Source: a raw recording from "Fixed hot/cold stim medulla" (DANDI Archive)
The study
Live larval zebrafish are imaged by two-photon microscopy while the water flowing past them is warmed and cooled, to ask how neurons of the medulla represent hot and cold. Optical planes are recorded one after another, each during its own run of the same sequence.

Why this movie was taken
It is one plane (index 10) of several from fish 91 (6 days post fertilisation, nac -/-; Elavl3-H2B:GCaMP6s), not chosen for what it shows. It is aimed at the medulla (hindbrain); neighbouring regions may be included. The single grey panel shows H2B:GCaMP6s in neuronal nuclei: each small spot is a nucleus, brighter when its neuron is active. 171 frames, each a 6.3 s average, cover 0-1068 s, so fast events are blurred. Pixels 0.893 µm; fixed contrast, slight smoothing, no motion or bleaching correction; the focal plane can drift, and the view may be rotated or mirrored. Approximate temperature: 25 °C at start; cools to 20 (29-80 s); 24.5 by 110 s; warms to 29 (141-169 s) and 32.6 (197-228 s); cools to 20 (311-416 s); warms to 24 (501-549 s) and 31 (629-667 s); cools to 26 (737-816 s) and 19 (872-926 s); warms to 27 (973-1014 s); dips to 25.5 by 1054 s, then rises to 27.8.

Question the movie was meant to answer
Does fluorescence of nuclei in this plane change with water temperature, and if so which nuclei, where and when?

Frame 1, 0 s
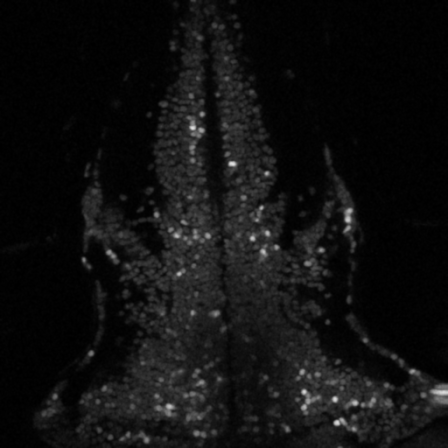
This plane cuts through the hindbrain of a 6-day-old zebrafish, where the medulla's two halves flank a dark midline and probably taper toward the spinal cord. The wide end is probably anterior hindbrain, perhaps reaching the cerebellum. Elavl3 drives H2B:GCaMP6s in most neurons, so each spot is a nucleus; the dark spaces between are probably mostly neuropil, fluid or unlabelled tissue. When a neuron fires, calcium enters the cell and spreads into the nucleus, where GCaMP6s brightens and then fades over seconds, so the signal is a slow trace of spiking.

In other work on larval zebrafish, trigeminal and other somatosensory neurons detect water temperature and pass it to hindbrain circuits that adjust swimming. Warming and cooling will test whether medullary neurons follow absolute temperature, its rate of change, or only heat or cold.

At 25 °C, before any change, most nuclei are uniformly dim, consistent with low firing. A scattered minority are bright: a short column beside the midline in the narrow medulla, a bilateral transverse group midway along, and many cells at the wide end. These may be tonically active, or simply express more indicator; one frame cannot separate the two, nor show any thermal tuning.

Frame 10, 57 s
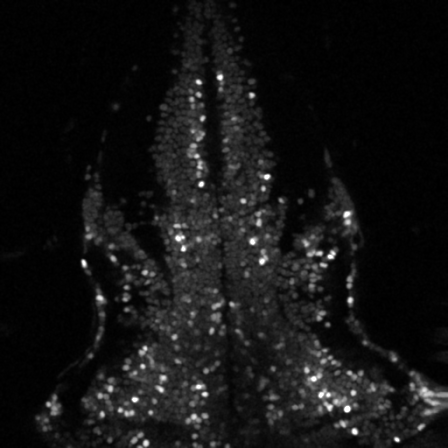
A subset of hindbrain neurons becomes more active as the water cools. Through the steady 25 °C period, activity flickers without building, and by 25 s much of the wide end is fairly quiet. After cooling starts at 29 s, nuclei brighten by 38 s and still more by 50-57 s, with the water at roughly 22 °C. Recruited cells lie on both flanks of the wide end, in the lateral clusters beside the hindbrain, in a small group hugging the midline between them, and in the paramedian medullary columns, more strongly on one side. Most neighbours stay dim, arguing against cooling simply brightening the indicator everywhere.

These cells are probably driven by cold-sensitive sensory input, directly or through local circuits, although arousal or swimming could contribute. Some column cells were already bright before cooling. Absolute cold and falling temperature remain indistinguishable.

The earlier 0 s pattern had partly changed by 13 s, so some of it was transient activity or a settling focal plane.

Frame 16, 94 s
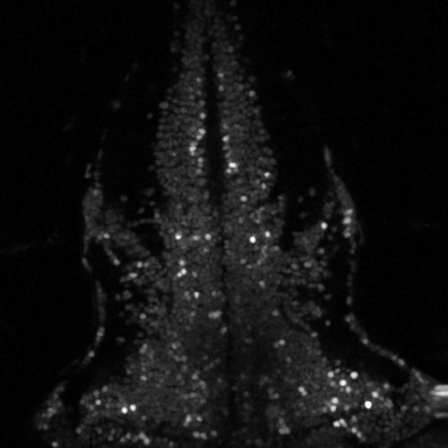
The cold-recruited population peaks near the cold extreme, then falls largely quiet as rewarming begins. Activity spreads from 57 s to a maximum around 75 s, adding neurons in the mid-hindbrain and strengthening the paramedian column. Much of it remains at 82 s, but it drops sharply by 88-94 s, especially across the wide end and lateral clusters.

Cooling at 57 s and rewarming at 94 s pass through roughly the same 22 °C, yet far fewer nuclei are bright at 94 s. Slow GCaMP decay would favour the opposite difference, so absolute cold alone explains this poorly. Falling temperature is probably part of the drive, although adaptation or arousal could contribute.

Not all cells follow this course. As the population falls silent, a tight pair of neurons in one wide-end flank lights up between 88 and 94 s, making them candidates for a response to rewarming or to release from inhibition. A paramedian group across the midline from the stronger column, already rising by 69-75 s, is brightest around 82-88 s and partly visible at 94 s; it may respond later or decay slowly. Slight focal drift could change individual cells, but hardly the widespread rise and fall.

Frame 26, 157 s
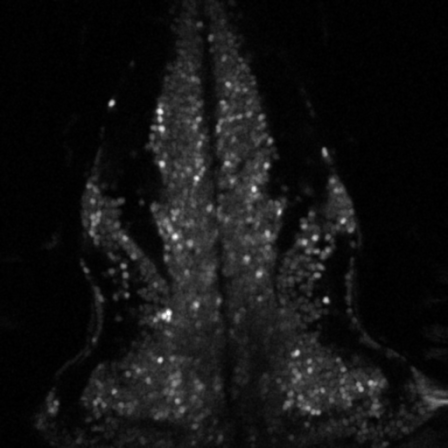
A broad set of hindbrain neurons briefly brightens as the water warms, after a comparatively quiet spell near 24.5 °C. Once the cold-recruited activity has faded, only scattered cells and the paramedian columns stay bright between 126 and 144 s. By 157 s, at roughly 27 °C, many nuclei are brighter along the medulla's lateral margins, through the mid-hindbrain and, more weakly, in the wide end, and a tight cluster lights up at one hindbrain border. One paramedian column, prominent just before, does not gain with the rest, so the change is not uniform.

The jump happens within one 6 s frame, with nuclei blurred, so a struggle or swim, perhaps provoked by the warming, fits better than a graded report of temperature; heat-sensitive input could still have triggered it.

The plane had moved between 94 and 126 s, opening the gap beside the hindbrain, which is a larger concern than I allowed earlier. But the outlines at 157 s still match those at 151 s, so most of this brightening is probably real activity rather than a new layer. One abrupt frame cannot establish warm tuning.

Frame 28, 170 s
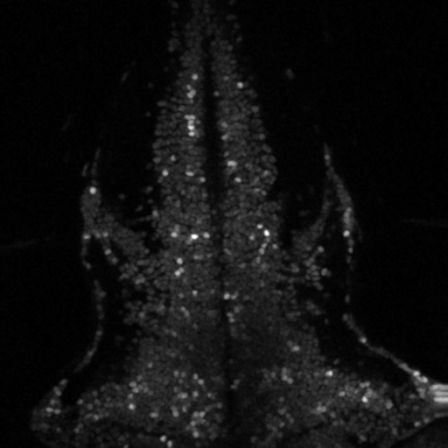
Warming to 29 °C leaves most hindbrain neurons in the current section only weakly active. The broad brightening at 157 s has largely gone by 163 s, although the water is still warming, so it behaved as a brief discharge, not a sustained heat response. At 170 s most medullary nuclei are dim but sharply resolved.

The tissue also moves through the focal plane, but mainly after 157 s: the lateral clusters change outline and the gaps beside the hindbrain narrow stepwise by 163 and 170 s. A struggle during the discharge could have displaced the preparation, or it may be shifting with temperature; neither can be seen directly.

At 163 s, near 28 °C, a small paramedian group of medullary nuclei is bright, on the side opposite the column seen earlier. It is missing at 170 s, but so are its neighbours, so that loss says nothing about activity.

A paramedian column, a bilateral transverse group midway along and scattered wide-end cells are bright at 170 s, resembling the pattern at 25 °C. These neurons may be tonically active or express more indicator, and their brightness is not evidence of heat tuning.

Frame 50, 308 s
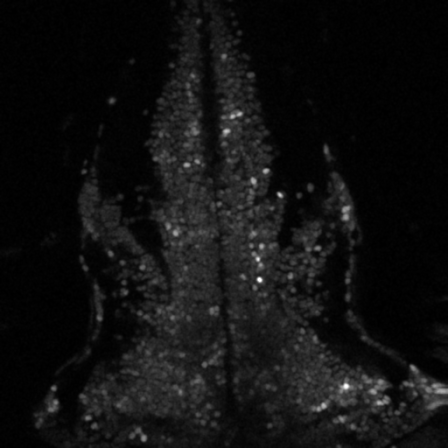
A strong burst of activity sweeps through the medulla during the second warming, then subsides while the water stays hot. At 195 s, near 29 °C, most nuclei are still dim. By 214 s, at roughly 31 °C, dense groups brighten along the medulla, far more in one half near the midline, with patches in the mid-hindbrain and wide end, while the lateral clusters barely change. The plane does shift between 207 and 214 s, but to a section like that at 170 s, which was dim; the bright cells then fade in place from 220 to 239 s, so this is activity.

Nuclei are smeared lengthwise at 214 s, so the fish probably struggled or swam. Rising heat may have triggered a lopsided motor command; in other work larvae mildly avoid 31.5 °C (PMC10071644). The 157 s event may have been a weaker such bout.

From 264 to 308 s few cells are bright, which argues against broad coding of absolute heat. A minority does the opposite: a small paramedian medullary group, also bright at 195 s, and a few mid-hindbrain neurons on the same side strengthen through this hold near 32 °C. They are candidate sustained-heat cells, although the section also drifts.

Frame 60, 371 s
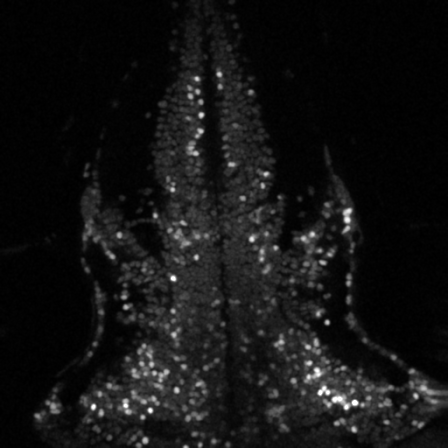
The hindbrain's cooling-responsive population switches on again while the water is still far from cold. Little changes from 308 to 327 s, but by 339 s, at roughly 29 °C, neurons begin to brighten on both flanks of the wide end. Recruitment then grows through 352 and 358 s to 371 s, spreading to the lateral clusters, the mid-hindbrain and a paramedian medullary column. These are much the same territories as in the first cooling, and most neighbouring nuclei stay dim.

At 371 s the water is near 25 °C, about the starting temperature at which the wide end was fairly quiet. This supports drive from falling temperature, or from cold relative to recent heat, over a fixed cold threshold. The gradual, bilateral build-up is unlike the abrupt, lopsided 214 s burst, so a single bout explains it poorly, though arousal may contribute.

Meanwhile the small medullary group across the midline, bright through the hot hold, dims between 346 and 358 s as the water falls from about 28 to 26 °C, and a bright mid-hindbrain neuron has already faded. Their neighbours stay recognisable, so these cells probably did fall silent, as heat-driven neurons should.

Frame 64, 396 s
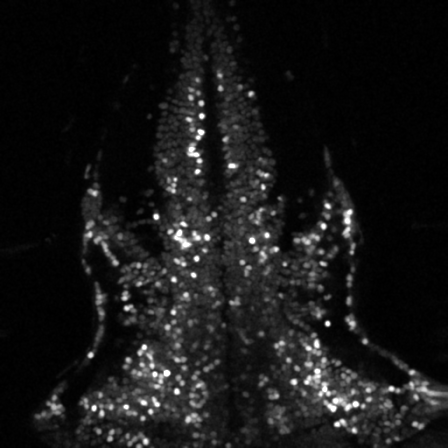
The cold response is still building as the water falls from about 25 to 22 °C, and it is now growing most in the mid-hindbrain. The wide end keeps recruiting: its share of bright tissue rises about 1.7-fold on each flank between 371 and 396 s. On the more active side of the mid-hindbrain the rise is about threefold, step by step through 383 s. Its partner across the midline rises about twofold, and the paramedian medullary column strengthens and lengthens toward the mid-hindbrain. Many medullary neighbours stay dim and tissue outlines nearly match, so drift or a general gain explains little of this.

In the first cooling, too, the wide end reached half of its maximum before the mid-hindbrain, though only by several seconds, and the column did not lag. The later mid-hindbrain cells probably have colder thresholds or integrate input over time. If cooling is roughly steady, rate alone should not keep recruiting neurons, so accumulated cooling or absolute cold probably contributes too, although slow nuclear calcium signals also delay the apparent rise.

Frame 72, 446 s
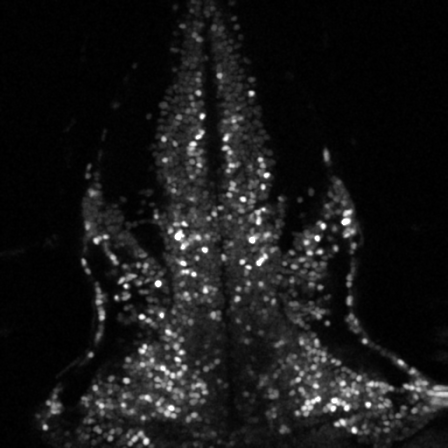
The hindbrain's cold response peaks just before cooling ends, then partly adapts while the water stays just below 20 °C. The wide end and the stronger paramedian column are brightest at 408 s, near 20.5 °C, and already weaker by 421 s, whereas mid-hindbrain neurons on the more active side keep brightening to about 415-421 s. By 440-446 s wide-end cells and that column have faded clearly, though the water continues to drift slightly colder; this supports a contribution from falling temperature, and adaptation. Mid-hindbrain clusters on both sides remain bright 30 s into this phase, probably too long for indicator decay alone, so some cells may report absolute cold or adapt slowly.

The column across the midline follows late: it starts to brighten only around 396-402 s and peaks at 421-427 s, as its counterpart weakens. It also lagged in the first cooling. Since it rises here without any warming, my suggestion that it might favour warming is not supported; it may have a colder threshold or receive delayed input.

The plane shifts between 433 and 440 s, so later single-cell losses and new nuclei near the medulla's tip are uncertain.

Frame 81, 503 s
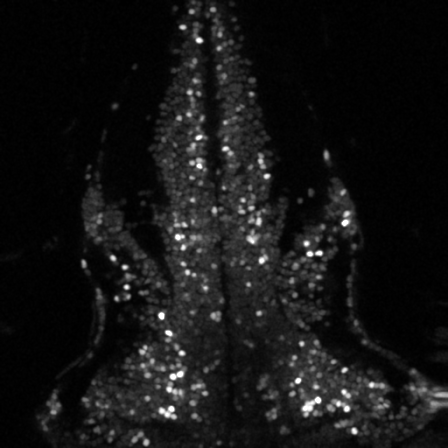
The cold response keeps adapting although the water drifts slightly colder, from about 19 to 18.4 °C, so most recruited neurons do not hold a steady report of absolute cold. Many moderately bright cells on both flanks of the wide end, in the lateral clusters and through the mid-hindbrain dim between 446 and 503 s. Part of the change is abrupt: between 452 and 465 s tissue outlines shift, and individual wide-end and medullary-tip nuclei appear or vanish, probably because the plane moved. From 465 s the section is steadier, yet wide-end activity still declines slowly, which fits sensory or circuit adaptation, although waning arousal or bleaching could contribute.

A minority persists to 503 s, almost 90 s after the main descent ended: wide-end cells, a few lateral-cluster neurons and bilateral mid-hindbrain cells. These could signal sustained cold, but the mid-hindbrain group resembles the transverse group bright at 25 °C, so tonic activity or high expression weakens my earlier absolute-cold reading there. Rewarming has barely begun, so it explains none of the decline.

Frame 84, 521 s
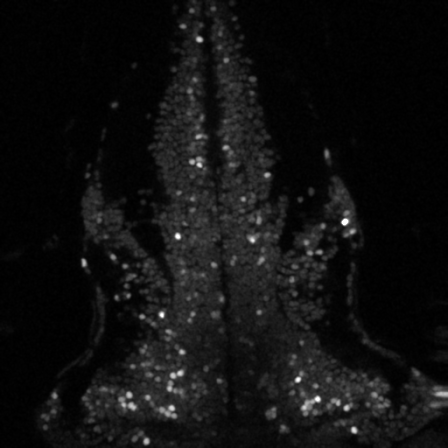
The remaining cold-associated activity shuts off as rewarming begins, with the water still only near 19-21 °C. The fall is already under way at 509 s, after about 1 °C of warming, and by 515-521 s many neurons have dimmed together on both sides of the mid-hindbrain, in the paramedian columns, the lateral clusters and the wide end. This is faster than the preceding adaptation and resembles the first rewarming. Warming probably withdraws cold-sensitive drive or recruits inhibition.

Many mid-hindbrain cells fall with the rest, so high indicator expression cannot explain them all, and a sustained-cold role regains support for those. The few that stay bright, one on one side and a small clump opposite, may be tonic or highly expressing.

Against this trend, a small cluster brightens on the outer part of one wide-end flank at 521 s. It includes the place where a pair lit up in the first rewarming, at 94 s, so these are promising candidates for neurons driven by rewarming or released from inhibition. Nuclei shift slightly from 515 s, so other individual gains and losses may reflect focus, though dim neighbours largely persist.

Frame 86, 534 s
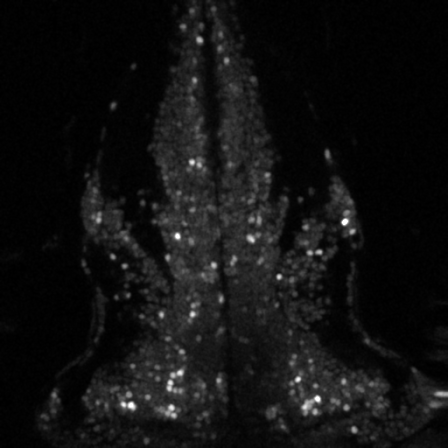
Early rewarming brings a few candidate warm-driven neurons but no broad recruitment, with the water near 21-22 °C. Between 521 and 528 s, while the section holds nearly still, a tight pair within one wide-end flank brightens further and a mid-hindbrain neuron on the same side joins. The pair keeps its level at 534 s. It occupies the same place as the pair that lit up at 94-107 s, when the water last rose from the cold, so chance activity is now less likely; the cells could be responding to rising temperature or to released inhibition.

The larger turnover at 534 s is mostly uninterpretable, because the plane moves. Medullary nuclei lose their crisp outlines, several paramedian cells disappear, and new bright nuclei appear near the midline and at the lateral-cluster borders. The 157 s frame was also blurred partway through warming, so a struggle or thermal movement of the preparation may recur with heating.

Several bright clumps at the wide end and single mid-hindbrain cells on each side persist, consistent with tonic activity or high expression.

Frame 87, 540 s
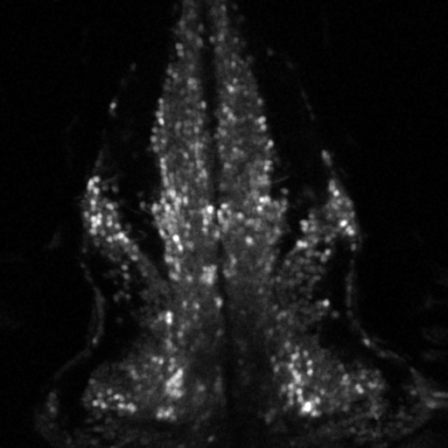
A broad, roughly bilateral set of hindbrain neurons probably becomes active within one frame, while the water is warming but still only about 23-24 °C. Bright nuclei now line the lateral margins of both medullary halves, pack the mid-hindbrain margin more densely on one side, flank the midline, and fill the lateral clusters and parts of both wide-end flanks. Heat itself cannot be the trigger at this temperature; rising temperature, or a struggle or swim accompanied by arousal, fits better. The near symmetry differs from the lopsided 214 s burst.

The lateral-margin pattern recalls 157 s, also partway through warming, so that reading regains some support. The section has changed again, however: a bright paramedian pair vanishes and the lateral clusters change outline. A few mid-hindbrain landmark nuclei seem to persist without brightening, arguing against a uniform gain. Movement could both recruit these neurons and expose another layer, so how many cells truly switched on remains uncertain.

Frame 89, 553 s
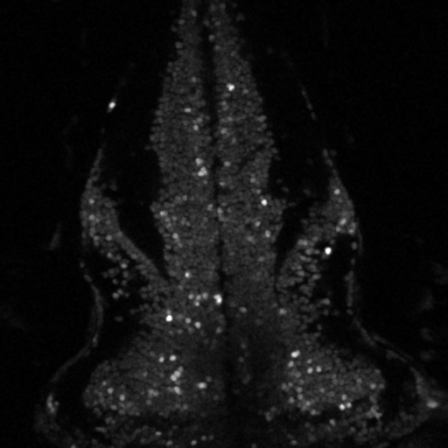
The broad burst dies away within about 13 s, as warming levels off near 24 °C, so it was a brief discharge rather than a lasting report of temperature. Many neurons along the medulla's lateral margins, the mid-hindbrain margin, beside the midline and in the lateral clusters are still recognisable but dimmer at 547 s, then nearly match their neighbours by 553 s. This graded loss in place fits calcium clearing from nuclei after firing stops. It strengthens the case that many of these cells truly switched on at 540 s, correcting my heavier emphasis on a different layer. The decline starts before warming ends, so a struggle or swim probably explains the burst better than sustained drive from rising temperature.

Focus still matters: nuclei sharpen, and the paramedian pair missing at 540 s returns, as does part of the transverse group, so those probably reflect the plane settling back. A few wide-end and mid-hindbrain cells stay bright and may be tonic or highly expressing.

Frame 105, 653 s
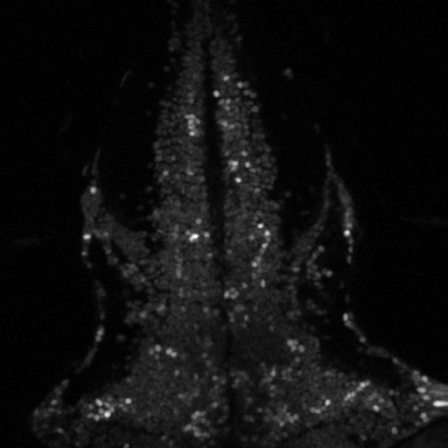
A small group of neurons in one wide-end flank fires strongly while the water sits near 24 °C, so this activity is probably spontaneous or tied to behaviour rather than driven by temperature change. About half a dozen neighbouring nuclei have become intensely bright by 572 s, gain members by 584 s, remain bright at 603 s and have mostly faded by 622 s. The opposite flank shows no matching group. Brightness lasting at least 30 s implies sustained or repeated firing, possibly a locally connected circuit. One paramedian medullary column also strengthens by 572-584 s, then weakens. Such episodes at constant temperature show that timing alone cannot make a cell thermal.

From 603 s the section shifts modestly. At 635 s, just after warming resumes, broad recruitment is absent. By 653 s, near 28-29 °C, the midline gap, lateral clusters and wide end all have new outlines, so a substantially different layer is in view. Its bright medullary groups and wide-end clumps could be heat-driven or tonic. Displacement again accompanies warming, consistent with a struggle or thermal movement of the preparation.

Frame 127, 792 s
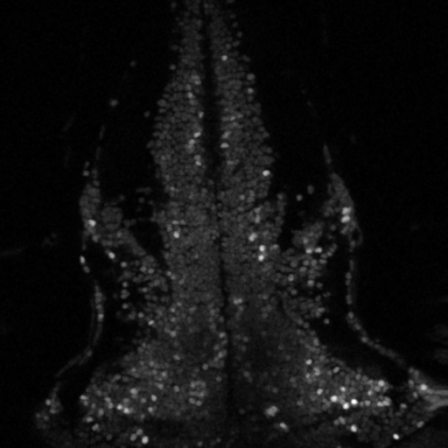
The hindbrain's cooling-responsive neurons answer this slower cooling only faintly while the water is still warm. Between 766 and 792 s, as it falls from about 29 to 27 °C, the wide-end flanks and a few lateral-cluster cells brighten modestly compared with 722 s. These territories also responded in both earlier coolings, which favours falling temperature, or cold relative to recent heat, over a fixed cold threshold.

Sustained 31 °C leaves most nuclei dim at 697-704 s. A moderate brightening through the medulla and mid-hindbrain at 710-716 s comes while temperature is steady, so it probably accompanies spontaneous behaviour. The fuller medullary pattern at 735-748 s appears before cooling begins and belongs to a shifted section, so it is no cooling response; displacement during steady heat also shows that movement is not specific to warming.

A few mid-hindbrain neurons on one side become intensely bright from about 680 to 729 s and fade by 766 s. One occupies the same place as a cell bright late in the previous hot hold, and the paramedian medullary group again dims by 785 s, near 28 °C. Repetition makes sustained heat drive plausible for this minority, though the section shifts as cooling begins.

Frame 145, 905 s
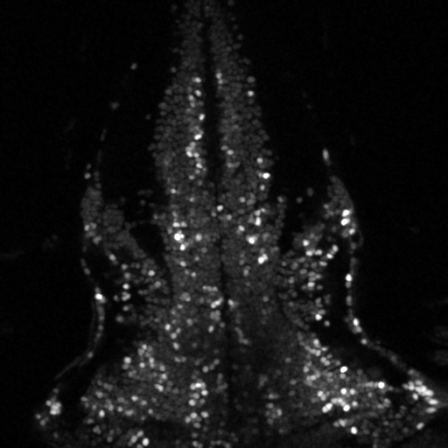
The hindbrain's cold-responsive circuit gives a small, fluctuating response to the end of the slow cooling, then fires much more strongly when cooling resumes into colder water. Wide-end activity peaks at 804 s, near 26.5 °C, and has roughly halved by 817 s although cooling is only just ending; after another brief rise at 829 s it is low at 848 and 867 s, while the water drifts from about 25.5 to 24.5 °C. Adaptation, or fluctuation around a weak drive, explains this better than the end of cooling alone.

By 886 s, only 14 s into the next descent and near 23 °C, the wide end, midline groups, lateral clusters and mid-hindbrain brighten. By 905 s, near 21 °C, they intensify in place on both sides, and one paramedian medullary column strengthens markedly. Many medullary neighbours stay dim, so neither focus nor a general gain explains it.

This descent is only about a third faster than the preceding one (roughly 0.09 against 0.07 °C per second) but reaches much colder water, so its far larger response suggests that absolute cold contributes alongside rate. A few mid-hindbrain cells on both sides stayed bright between the descents, suggesting tonic activity that cooling enhances.

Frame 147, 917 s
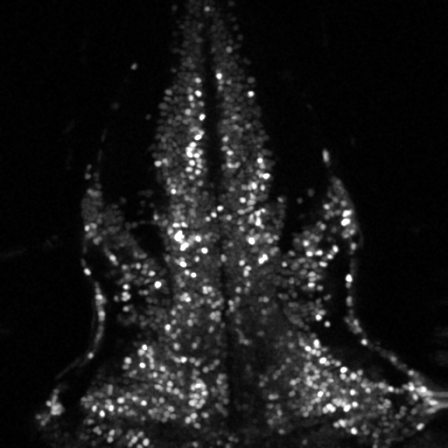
The cold response widens from its usual groups into much of the hindbrain as the water falls from about 21 to 20 °C. Recruitment comes in two large steps. At 911 s neurons on both wide-end flanks, on both sides of the mid-hindbrain and in the paramedian columns brighten strongly, and at 917 s they gain again, joined by a lateral medullary group extending toward the mid-hindbrain on one side. Tissue outlines and previously bright nuclei largely keep their places, while a small midline group dims and parts of the lateral clusters barely change, so neither focus nor uniform gain explains most of it.

Stronger cold drive probably recruits higher-threshold cells. This descent is somewhat slower than the second one, so record steepness cannot be the reason; the approach to the coldest water, or build-up over the descent, fits better. The speed of the steps, reaching medullary neighbours that were dim at 905 s, suggests an added arousal or motor discharge, though no swim is visible and a tiny focal shift could add some cells.

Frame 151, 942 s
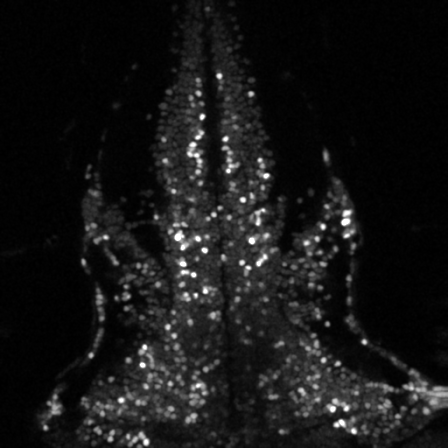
The hindbrain's cold response contracts as cooling ends and the water settles near 19 °C. The neurons that joined together at 917 s are already dimmer at 924 s, just before the descent finishes, including the lateral medullary group. This supports a brief added discharge at 917 s rather than steady recruitment by cold. Both wide-end flanks and many lateral-cluster cells then fade gradually to 942 s. Nuclei hold their places and stay recognisable, so activity has dropped, probably through sensory or circuit adaptation once falling temperature no longer drives it, with slow calcium clearance stretching the decline.

Bilateral mid-hindbrain cells remain bright, and a few strengthen, again suggesting sustained cold signalling or tonic firing. The stronger paramedian column weakens in part, while several cells in its counterpart across the midline brighten. That reversal also occurred when the second cooling ended. With warming absent both times, a delayed response or release from inhibition remains likely.

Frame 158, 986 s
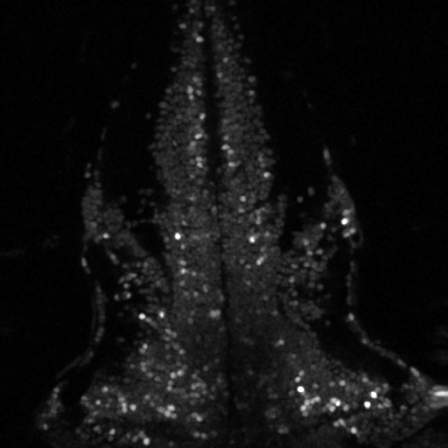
The hindbrain's remaining cold-associated activity shuts off within about 13 s of rewarming, with the water still only near 19-20 °C. During the hold at 19 °C it wanes slowly from 955 to 974 s, then drops at 980 s and further by 986 s across the bilateral mid-hindbrain, lateral clusters, wide end and both paramedian columns. Neuronal nuclei nearly hold their places, so focus explains little. This third such shut-off comes at temperatures where cooling had excited many of these cells, so warming probably withdraws cold drive or recruits inhibition.

Most mid-hindbrain cells that outlasted the descent now fall, favouring sustained cold signalling over high expression; one prominent cell on each side persists. The later-rising paramedian column also dims, as a cold-driven column should.

At 986 s a small spot of activity appears in one wide-end flank, at the place of the pair that lit up in both earlier rewarmings from the cold, a third recurrence that favours a real response to rewarming or disinhibition. A few neurons in the opposite flank also strengthen by 974-986 s, but some bright cells near the flanks lit up before warming, so heat did not start those.

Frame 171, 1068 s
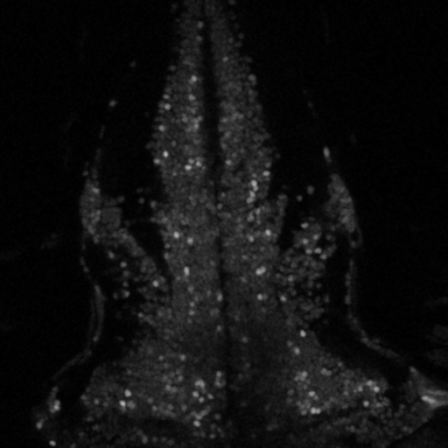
Rewarming probably triggers another brief, broad hindbrain discharge, which ends while the water is still warming. At 999 s, near 23 °C, neurons brighten through both medullary halves, more in one, and in the mid-hindbrain and wide end. Their nuclei are smeared lengthwise, so a struggle or swim fits better than heat coding; by 1011 s most are dim. The wide-end pair seen in both earlier rewarmings peaks before it, at 993 s near 22 °C, and has faded by 1005 s although warming continues, so it signals the rise out of cold rather than heat.

The plane then moves, opening the gaps beside the hindbrain by 1030 s, so most of the new medullary cells cannot be called recruited. The small paramedian group seen near 28-32 °C is among them; within this steadier layer it fades in place between 1037 and 1056 s as the water dips below 26 °C, like a warm-driven group. Some wide-end and lateral-cluster neurons brighten by 1043 s during the dip and dim again by 1056 s, hinting at cooling sensitivity at warm temperatures.

At 1068 s the bright cells are scattered and may be tonic or spontaneous. Across the run, cooling responses recur in the same territories, whereas sustained heat signals are limited to a few candidate cells.

